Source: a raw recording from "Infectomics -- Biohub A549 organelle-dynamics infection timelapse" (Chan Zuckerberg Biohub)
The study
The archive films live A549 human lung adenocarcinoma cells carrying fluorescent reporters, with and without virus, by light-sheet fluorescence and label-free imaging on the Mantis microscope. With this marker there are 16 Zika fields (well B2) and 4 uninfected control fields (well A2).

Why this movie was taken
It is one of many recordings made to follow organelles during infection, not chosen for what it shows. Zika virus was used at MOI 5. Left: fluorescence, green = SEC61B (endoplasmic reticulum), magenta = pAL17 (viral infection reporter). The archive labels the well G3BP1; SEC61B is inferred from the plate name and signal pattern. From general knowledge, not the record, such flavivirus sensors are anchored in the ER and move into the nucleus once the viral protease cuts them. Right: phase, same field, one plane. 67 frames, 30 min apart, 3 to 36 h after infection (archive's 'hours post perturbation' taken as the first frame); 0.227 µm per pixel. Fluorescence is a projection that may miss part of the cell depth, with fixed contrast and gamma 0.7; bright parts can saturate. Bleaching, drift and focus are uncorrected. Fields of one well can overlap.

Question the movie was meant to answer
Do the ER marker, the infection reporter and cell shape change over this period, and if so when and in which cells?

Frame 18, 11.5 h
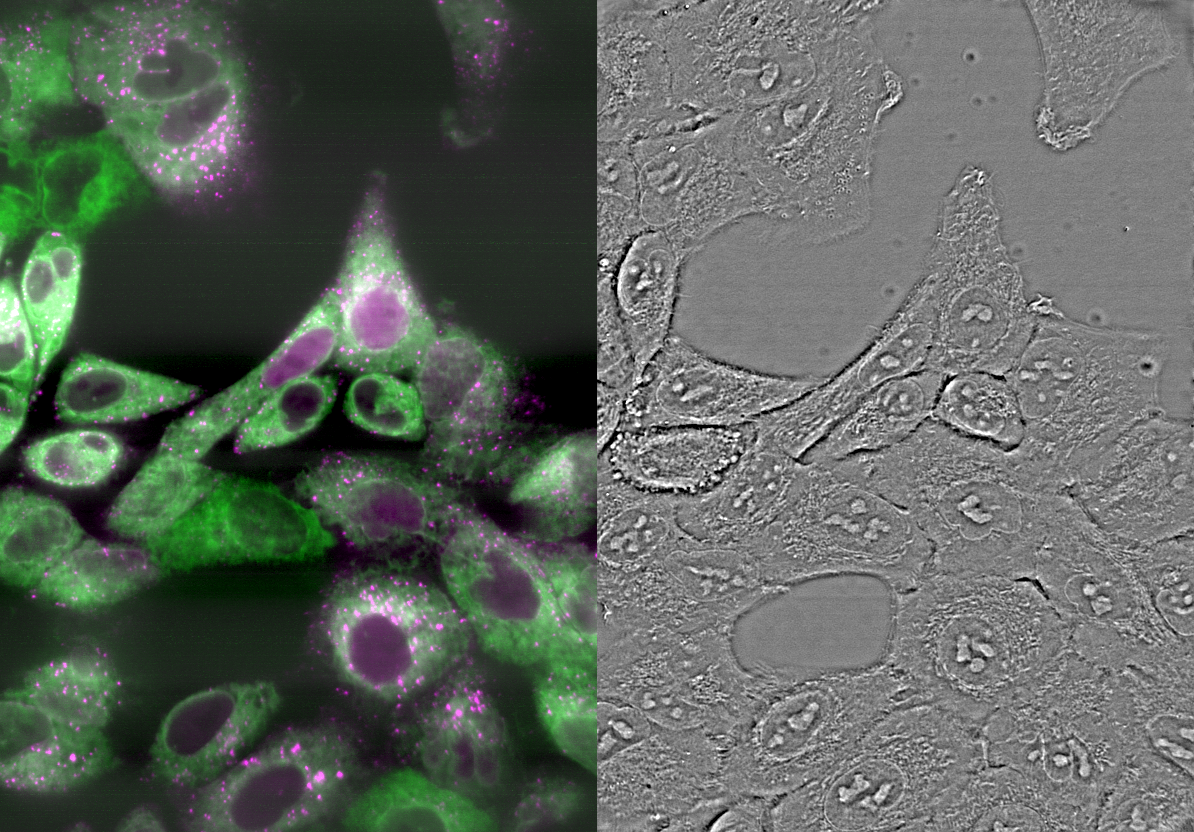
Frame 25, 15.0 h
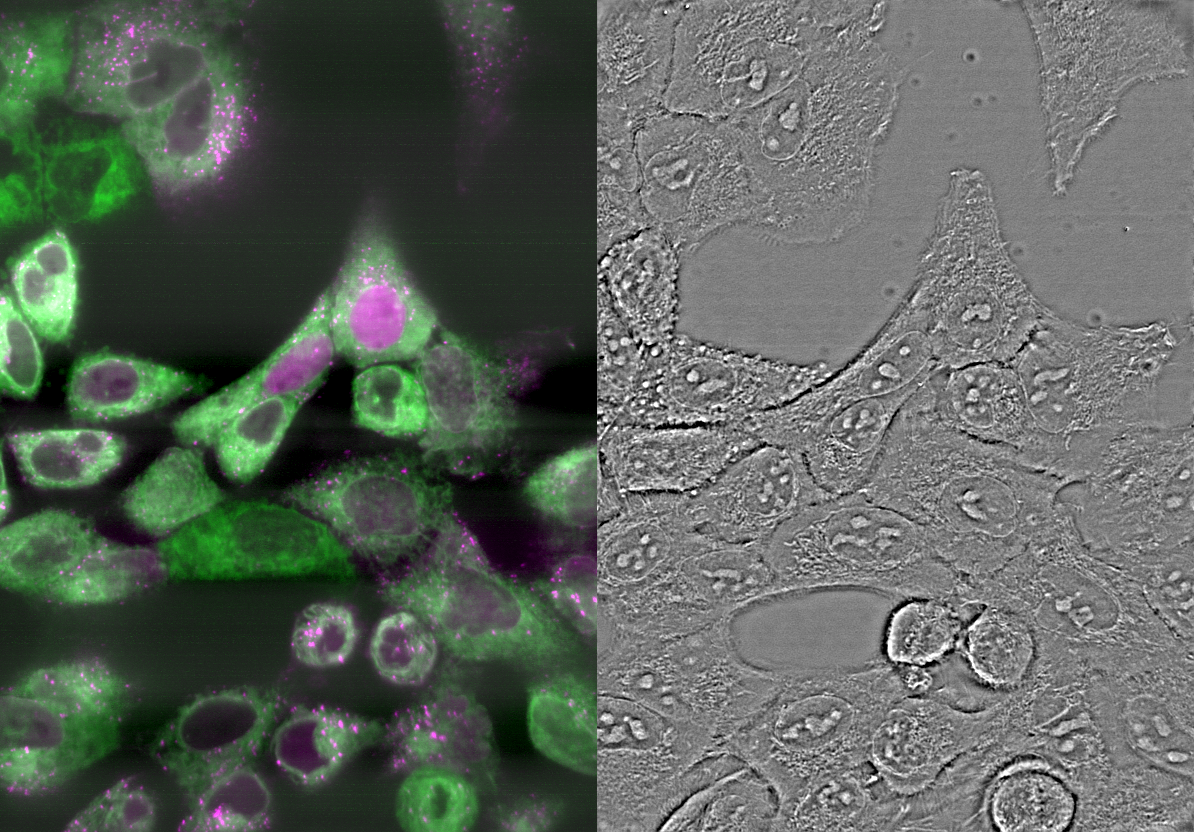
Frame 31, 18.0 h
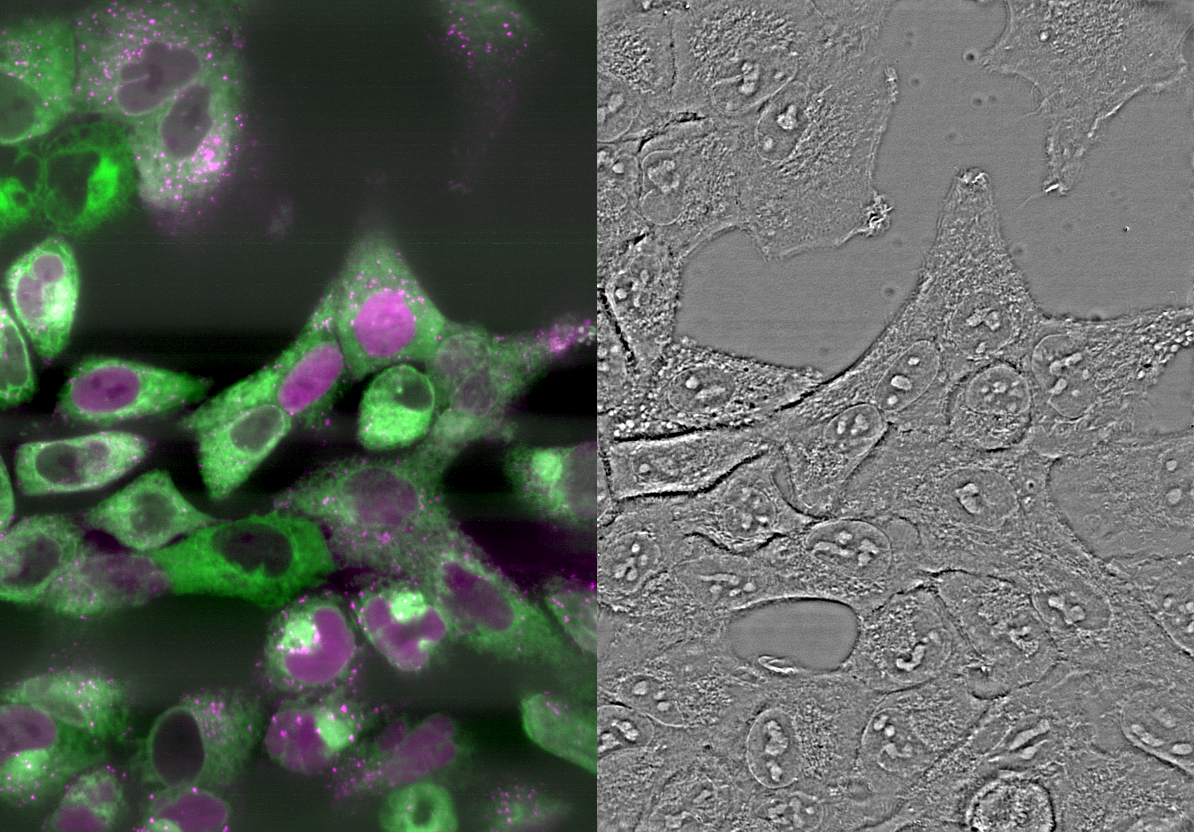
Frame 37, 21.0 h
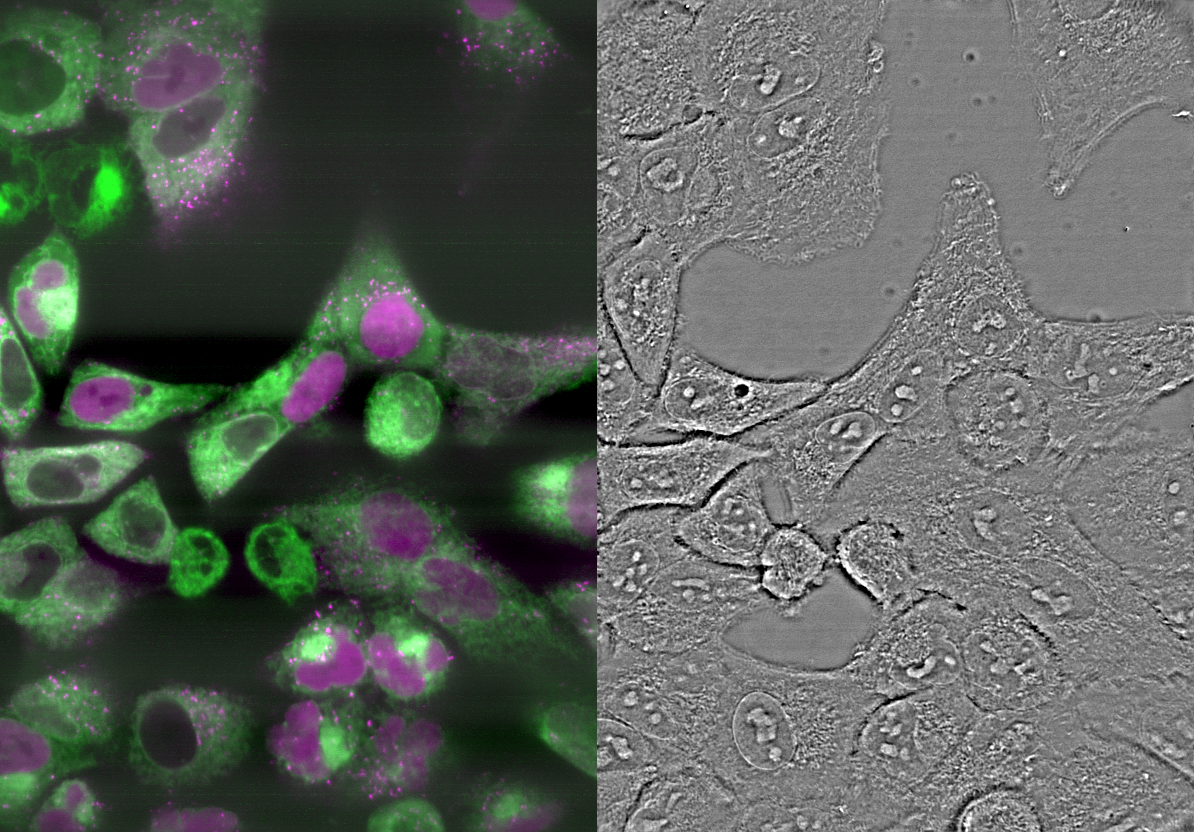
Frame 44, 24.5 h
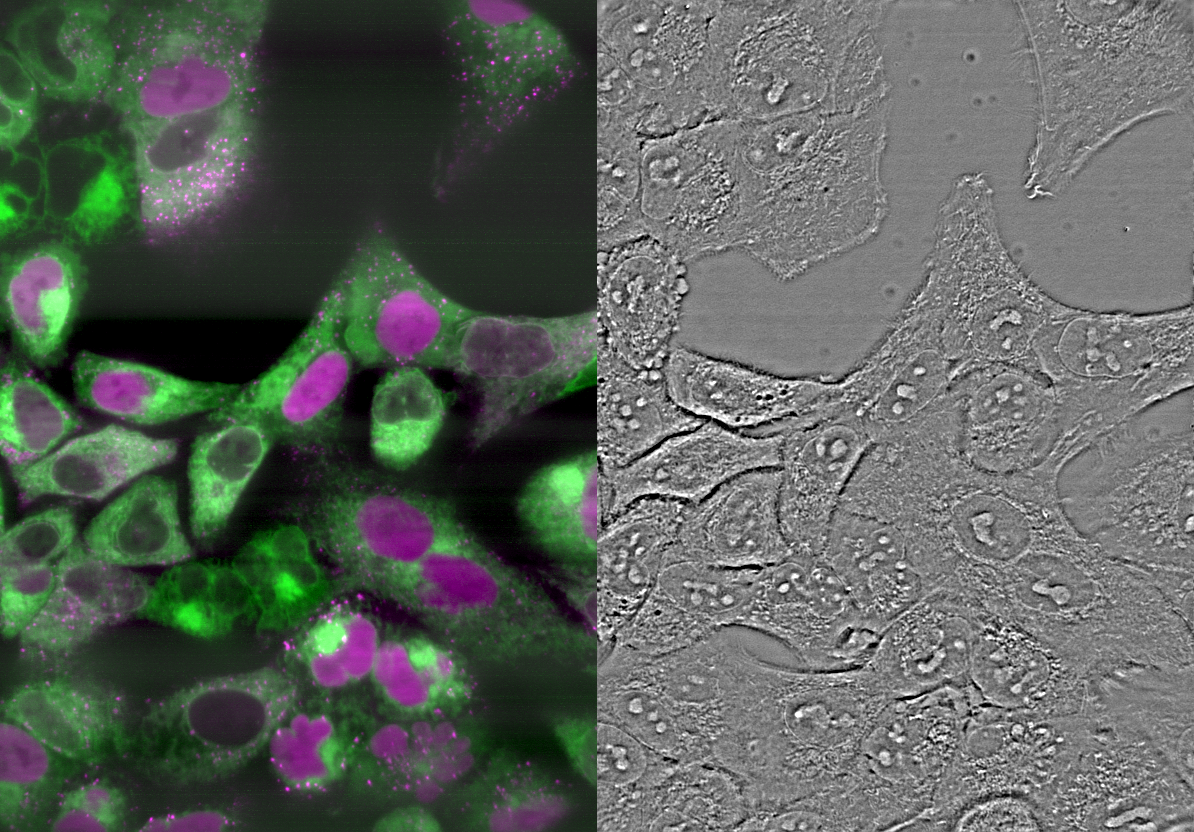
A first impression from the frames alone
Mitotic exit may trigger consolidation of ER masses and nuclear reporter entry once infection is established. Seen: three divisions completed at about 14-20.5 h were followed within about 1-2.5 h by compact ER masses in at least one daughter, and in both for two pairs. The broad mother had a dim to moderate nucleus amid abundant cytoplasmic reporter, but her daughters' nuclei were strongly positive by 16 h. Divisions before about 10 h gave daughters with spread ER for hours. Known: ER is reorganised and soluble nuclear proteins mix with cytoplasm during open mitosis. Inference: mitosis may gather scattered replication membranes into one body and reset reporter location, so division could set when infection becomes visible. Undivided cells also form masses, so it would be an accelerator rather than a requirement. The 26.5 h daughters, which did not form prompt masses, are a counterexample unless they were uninfected.

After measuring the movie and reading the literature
Zika ER masses appear soon after late divisions
In Zika-infected lung cells, 9 of 23 daughters of late divisions gathered their endoplasmic reticulum into one dense lump within about 3 hours, but 18 of 69 undivided neighbours also did so over nine hours, and the infection reporter built up gradually in the nucleus rather than jumping at division.

Two tests come first because they limit the claim. The decisive one, a blinded, tracked, infection-stage-matched comparison with viral staining or cell-cycle arrest, could not be run. A cruder time-matched count was run. Outside the discovery field it gave 3 of 9 daughters with a mass within about 3 h against 12% expected (p about 0.09): suggestive, not established.

What is seen. Three main-movie mothers with evenly spread ER divided at about 14-20.5 h, and 5 of 6 daughters formed compact juxtanuclear ER bodies within about 3 h. Over all late divisions in four infected fields the count is 9 of 23 daughters, 4 of 15 outside the main field. About ten control divisions gave none that lasted, so the masses belong to infection. Late divisions whose daughters stayed reporter-negative gave none either.

What counts against a mitotic trigger. 18 of 69 undivided cells acquired the same bodies at 13.5-22.5 h, so division is not required and coincides with a population-wide transition. Outside the matched window only 1 of 8 daughters formed a prompt mass. Two mothers already carried one.

The reporter claim fails in the divisions measured. The broad cell's nuclear signal was rising before rounding, was low in the ER-free centre at metaphase, restarted at 0.19-0.20 against 0.226 and then rose about 0.05 per hour; an undivided flat cell rose about 0.04 per hour. Another cell's nucleus brightened only about ten hours after dividing. One daughter looked quick, by eye only.

Could imaging produce it? Projection, gamma and saturation can make a small thick daughter look denser, and rounding itself changes the projected area. They do not easily explain bodies lasting many hours after spreading, or their absence in control daughters, but they could advance the apparent onset. Half-hour frames limit timing.

Reading, about 60%: the virus concentrates ER on its own schedule and division in that window makes the body assemble visibly and quickly. True acceleration is possible, about 28%. The cause is untested, and the claim extends only to these cells of one well, whose fields may overlap.

The record reports nothing on this. The nearest paper opened, PMC10754076, already describes perinuclear convergence of Zika ER clusters from 16 h, and PMC9640912 a gradual nuclear rise of a similar reporter. Only the unproven link to mitotic exit is left as new.

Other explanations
1. Mitotic exit truly accelerates ER consolidation in established infection, about 28%. FOR: main 5 of 6; other fields 3 of 9 against 12% expected. AGAINST: not significant outside the discovery field, sisters not independent, unblinded eye scoring, infection stage not matched; outside the f22-38 window only 1 of 8 daughters (main f48 0 of 2; B2_002000 f44 0 of 2, f45 1 of 2, f59 0 of 2).
2. Mass carried through division, about 7% as a general account. FOR: 2 mothers already had a dense patch (B2_001002 f36, B2_000001 about f56). AGAINST: the three main mothers had spread ER.
3. Mitosis resets reporter location by open-nucleus mixing, about 3%. AGAINST: no step at exit; low reporter in the metaphase ER-free zone; a bright-reporter B2_001002 cell divided at f16, its nucleus stayed 0.22-0.24 to f31 (one point 0.28 at f35) and rose only after about f39.
4. Ordinary post-mitotic ER asymmetry without virus, about 2% for lasting masses. Controls show only diffuse, mostly transient asymmetry.

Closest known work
PMC10754076 (opened), nearest. Same: live Zika-infected cells form scattered ER clusters that grow, merge and converge into a perinuclear main replication compartment, rising from 16 h, in >80% of infected cells at 32 h. Differs: HeLa, another ER marker; a find for mitosis, mitotic, cell division and daughter returned no passage on them. Left as new: only the timing relation to mitotic exit, which is not established here.
PMC9640912 (opened). Same: ER-anchored protease reporter, live dengue infection, nuclear signal from about 8 h then linear rise, none in mock. Differs: dengue, U2OS; no relevant passage on division.
PMC11915877 (abstract only): JEV NS1 concentrates perinuclear ER independently of cytoskeleton.
PMC7708840 (abstract only): Zika forms dense central ER tubular matrices.
PMC5180086 (abstract only): Zika causes mitotic abnormalities in neural progenitors.
PMC10127671 (abstract only): cell division relocates HBV capsid; same kind of idea, other virus.
No paper linking mitotic exit to flavivirus ER consolidation was found (searches 20-23, 27, 34, 35).

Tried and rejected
Automated ER-blob tracks separate infected from control fields, but onsets are late or fragmented for some cells (right broad daughter detected at f37 though visible by f28) and flat or dying cells give false tracks, so onsets were scored by eye. The first draft's undivided rate used guessed denominators; a check replaced it with 75 sampled cells. Those cells were picked from a montage and viewed every 1.5 h in fixed crops, so migrating cells and weak masses can be misjudged. The infected-only comparison uses assumed fractions. Whole-cell totals through the broad cell's division fell by about half in both channels; hand-set ellipses and possible loss of depth in a round cell make them unusable. Daughter nuclear measures in B2_002000 f34 were low (0.16-0.21 after exit against 0.28 before), against prompt nuclear entry; those in B2_002000 f12 fell and then rose over 9 h. One candidate division (B2_002000 f33, right edge) was a cell entering the field.

